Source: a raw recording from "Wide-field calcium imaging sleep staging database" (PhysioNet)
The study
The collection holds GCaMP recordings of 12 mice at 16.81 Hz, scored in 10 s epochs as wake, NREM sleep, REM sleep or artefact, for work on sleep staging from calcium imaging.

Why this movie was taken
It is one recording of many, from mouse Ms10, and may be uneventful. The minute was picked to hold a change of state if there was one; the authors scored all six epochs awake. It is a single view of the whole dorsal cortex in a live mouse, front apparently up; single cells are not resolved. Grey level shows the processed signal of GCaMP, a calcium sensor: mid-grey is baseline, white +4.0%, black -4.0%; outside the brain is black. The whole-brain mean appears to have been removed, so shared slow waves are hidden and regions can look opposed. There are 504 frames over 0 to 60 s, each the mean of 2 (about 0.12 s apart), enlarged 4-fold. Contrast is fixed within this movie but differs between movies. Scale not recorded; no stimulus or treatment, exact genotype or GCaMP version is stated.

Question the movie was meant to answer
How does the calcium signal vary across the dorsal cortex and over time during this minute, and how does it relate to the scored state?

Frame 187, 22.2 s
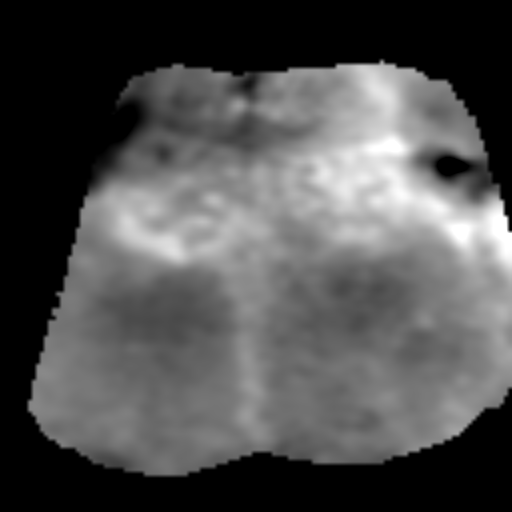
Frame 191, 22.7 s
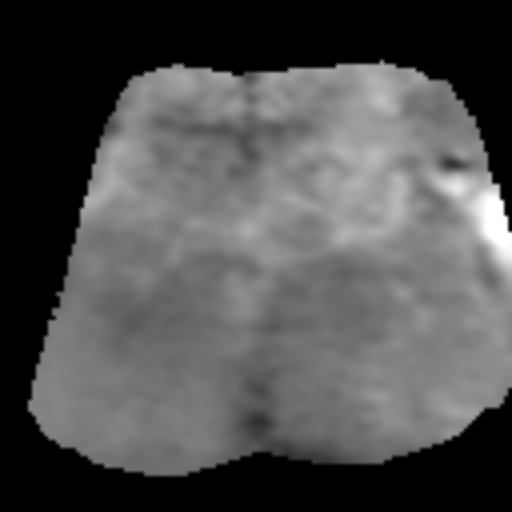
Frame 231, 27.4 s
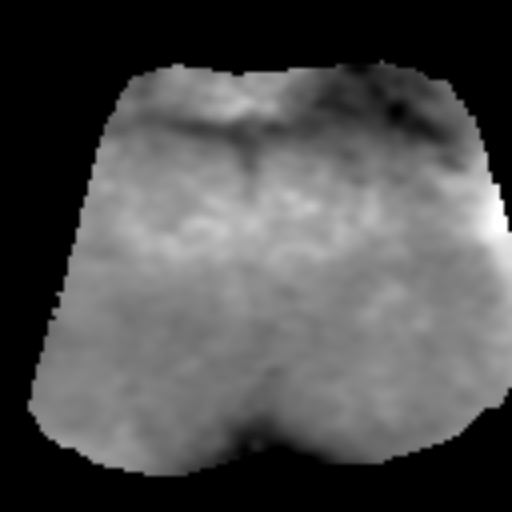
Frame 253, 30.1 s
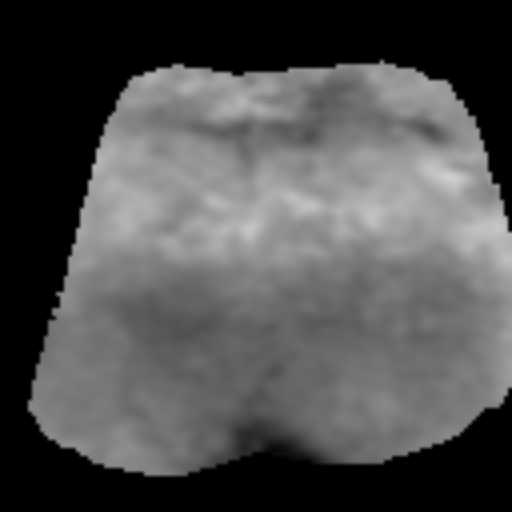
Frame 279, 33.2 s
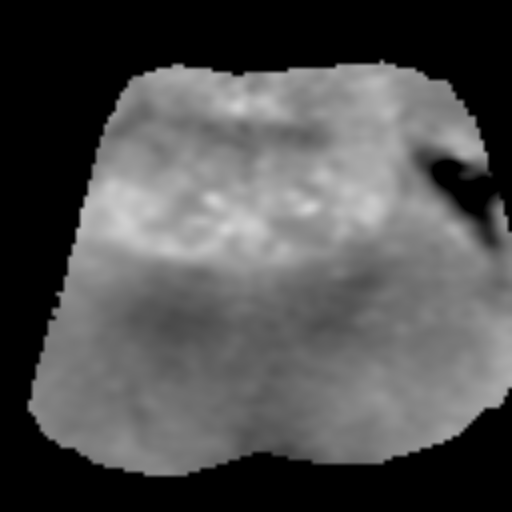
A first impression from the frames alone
The cortex seems to move between two fixed texture patterns: a brief visit at about 22-24 s, then a lasting switch at about 36-37 s. Seen: until about 21.5 s, and again at 25.6-35.9 s, the rear midline carries a dark triangular basin and parietal cortex is mostly smooth. At 22.7-23.9 s the basin is gone, the midline is beaded and the margin-loss hemisphere is mottled. By 25.6 s the first pattern has returned. At 36.7 s the beaded midline and fine parietal spots appear again. The spots remain in place in most later frames, with a fine curved bright line near the lateral margin, and the basin never regains its earlier saturation. Inference: the brain may settle in two resting positions under the skull or window, the second reached briefly once and then kept. Part of the apparent slow cortical division would then be a step in registration rather than a gradual change in activity. The notes treat these changes as separate local events. Lasting vascular tone or focus change are alternatives.

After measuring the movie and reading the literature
Recurring cortex texture mostly fades; no two-state switch
In one awake mouse, a similar fine texture appears abruptly in the brain image at about 22 and 36 seconds, but it mostly fades over seconds instead of staying as a second fixed state; its cause could not be tested, though a blood-vessel, movement or processing effect is likelier than brain activity.

First, what could not be tested: whether the brain moved. That needs raw fluorescence or reflectance frames, which are absent. The reader's further claim, two image states with the second kept, could be tested and came out against.

The recurrence is real but limited. With slow spatial variation removed, the changes at 22-24 s and 37-38.5 s resemble each other in 3 of 4 regions (r 0.60-0.67), and not at the right lateral margin (-0.05). Outside the visit, earlier times reach at most 0.30-0.49 in those three. All frames are distinct.

The permanence fails. I built a synthetic movie from quiet frames plus a true two-state step. A two-cluster split recovered its sequence in 3 of 3 regions; the real movie followed it in 0 of 3. On the visit's own template, the synthetic step stayed high while the real score fell, from 37-38.5 s to 55-60 s: 0.94 to 0.22 in rear midline, 0.93 to -0.06 in right parietal, 0.87 to 0.42 in left parietal. I withdraw an earlier argument from BIC, which failed this control.

Some evidence favours the reader. Midline and left parietal remain above their 27-32 s level, though not clearly above levels early in the movie, and midline splits once, at 36.5 s. Of six parietal spots, four rose and two fell across 36 s, and five were higher by 40-45 s, although they were faintly present before. The rear basin never regains its 25-36 s depth, but does return to its level at 3-10 s.

Other movies give moderate repetition: 4 of 7 abrupt texture events relax, in 3 of 5 movies; two movies have no event by the same threshold.

The cause is inferred. Both main events coincide with frame jumps, and jump patterns overlap part of the midline texture. Yet only 3 of 7 jump bouts here, and 4 of 27 elsewhere, accompany a texture event, including 0 of 17 in Ms10_fc4. The texture also lacks the directional signature of simulated sideways shifts, which leaves focus change, rotation, or vessels. Fast onset counts against a purely vascular origin. Removal of the global signal could also leave a fixed pattern, and an unknown temporal filter could shorten a step; neither can be excluded fully. I put vascular residue at 40%, motion or focus 30%, neural 15%, processing 10%, and the reader's model 5%.

The nearest paper opened, PMC12119086, shows vessel-linked fluorescence change at locomotion onset without a calcium sensor. PMC8608657 treats haemodynamic components as routine. The source paper was not found. Nothing mechanistic is new here; the practical point is caution in reading fine texture in the seconds after 22 and 36 s as neural activity.

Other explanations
Probabilities are for the main cause and sum to 100% with vascular 40%.
1. Two fixed positions, the second kept: 5%. For: shared pattern, midline residue and single midline split at 36.4-36.5 s. Against: 0 of 3 regions follow the two-state sequence that the same test recovers in 3 of 3 synthetic regions; scores decay.
2. Transient motion or focus change, relaxing: 30%. For: fast onset; 2 of 2 events with a frame jump; fast-jump components (event windows excluded) explain 32-34% of midline and 13-20% of right parietal pattern against shifted levels of 13% and 5%; from Ms10_fc4 30% in midline. Against: only 3 of 7 jump bouts in this movie lie within 1 s of a texture event, 0 of 17 in Ms10_fc4, 4 of 27 over the five other movies, and only 4 of 7 other-movie events have a jump; overlap is at or below the shifted level for Ms10_fc4 right parietal post pattern (3%), Ms10_fc7 midline post pattern (5%) and most left parietal cases; no directional signature, which argues against uniform lateral shift but not focus change or rotation.
3. Processing: 10%. For: mask mean has sd 0.009%, so the global signal was removed; removal with pixel-specific weights could print a fixed pattern whenever the removed signal moves. Against: regional scores share only r 0.52-0.73 and follow different courses. Cannot be tested, because the removed signal is gone.
4. Neural calcium: 15%. Against: pixel-scale beads and mottling at fixed places, tied to abrupt events. No test excludes a contribution.

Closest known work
Nearest, PMC12119086 (passages opened): GFP, a calcium-independent marker, changes by about 1% at locomotion onset in mouse cortex, correlated with vessel dilation and spatially heterogeneous; body movements are said to move the brain relative to the skull, with small motion of different kinematics. Same: non-neuronal fluorescence change around behaviour, also in widefield. Different: known behaviour and a GFP control; no relaxing fine texture or two-position claim in the passages read. What is left as new here: only the description of this pattern in one recording, with no new mechanism.
PMC8608657 (passages opened): widefield GCaMP pipeline that removes haemodynamic components by PCA/ICA and registers sessions; expects such components, describes no event-locked relaxation in the passages read.
PMC7318612 (not opened, abstract beginning): z-motion artefacts in behaving mice; multiphoton at synaptic scale.
PMC11177117 (not opened, abstract beginning): widefield system with reflectance channels, the control missing here.

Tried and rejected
Could not run: displacement and motion correction on raw frames, reflectance check for vessels, reversal of global-signal removal. 
BIC for number of states: withdrawn, fails its positive control. 
Texture cross-correlation: zero shift between visit and post patterns in midline and right parietal, 0.5 reduced pixel in left; no test of motion, because dF/F texture need not translate. A -0.5, 1.5 pixel optimum in left parietal (16-21 vs 48-60 s, r 0.65 to 0.74) was not reproduced in the other two regions. 
D1.D2 and D2.D3 correlations (-0.59 to -0.83) share a window and are not key evidence. 
Earlier event-locked decays in other movies used the same frames for template and score and no null; replaced by a check. 
Claim that only midline keeps a residue: withdrawn; left parietal does too. 
Display and excerpting: mean of 2 frames and 4-fold enlargement smooth the image but cannot create a delayed return; the one-minute excerpt hides what preceded 0 s and whether the residue persists. A temporal high-pass filter can turn a step into a decay; one common filter is disfavoured, because regions relax at different rates and 28% of strongly changed pixels keep half their change for over 10 s, but the filtering used is unknown.

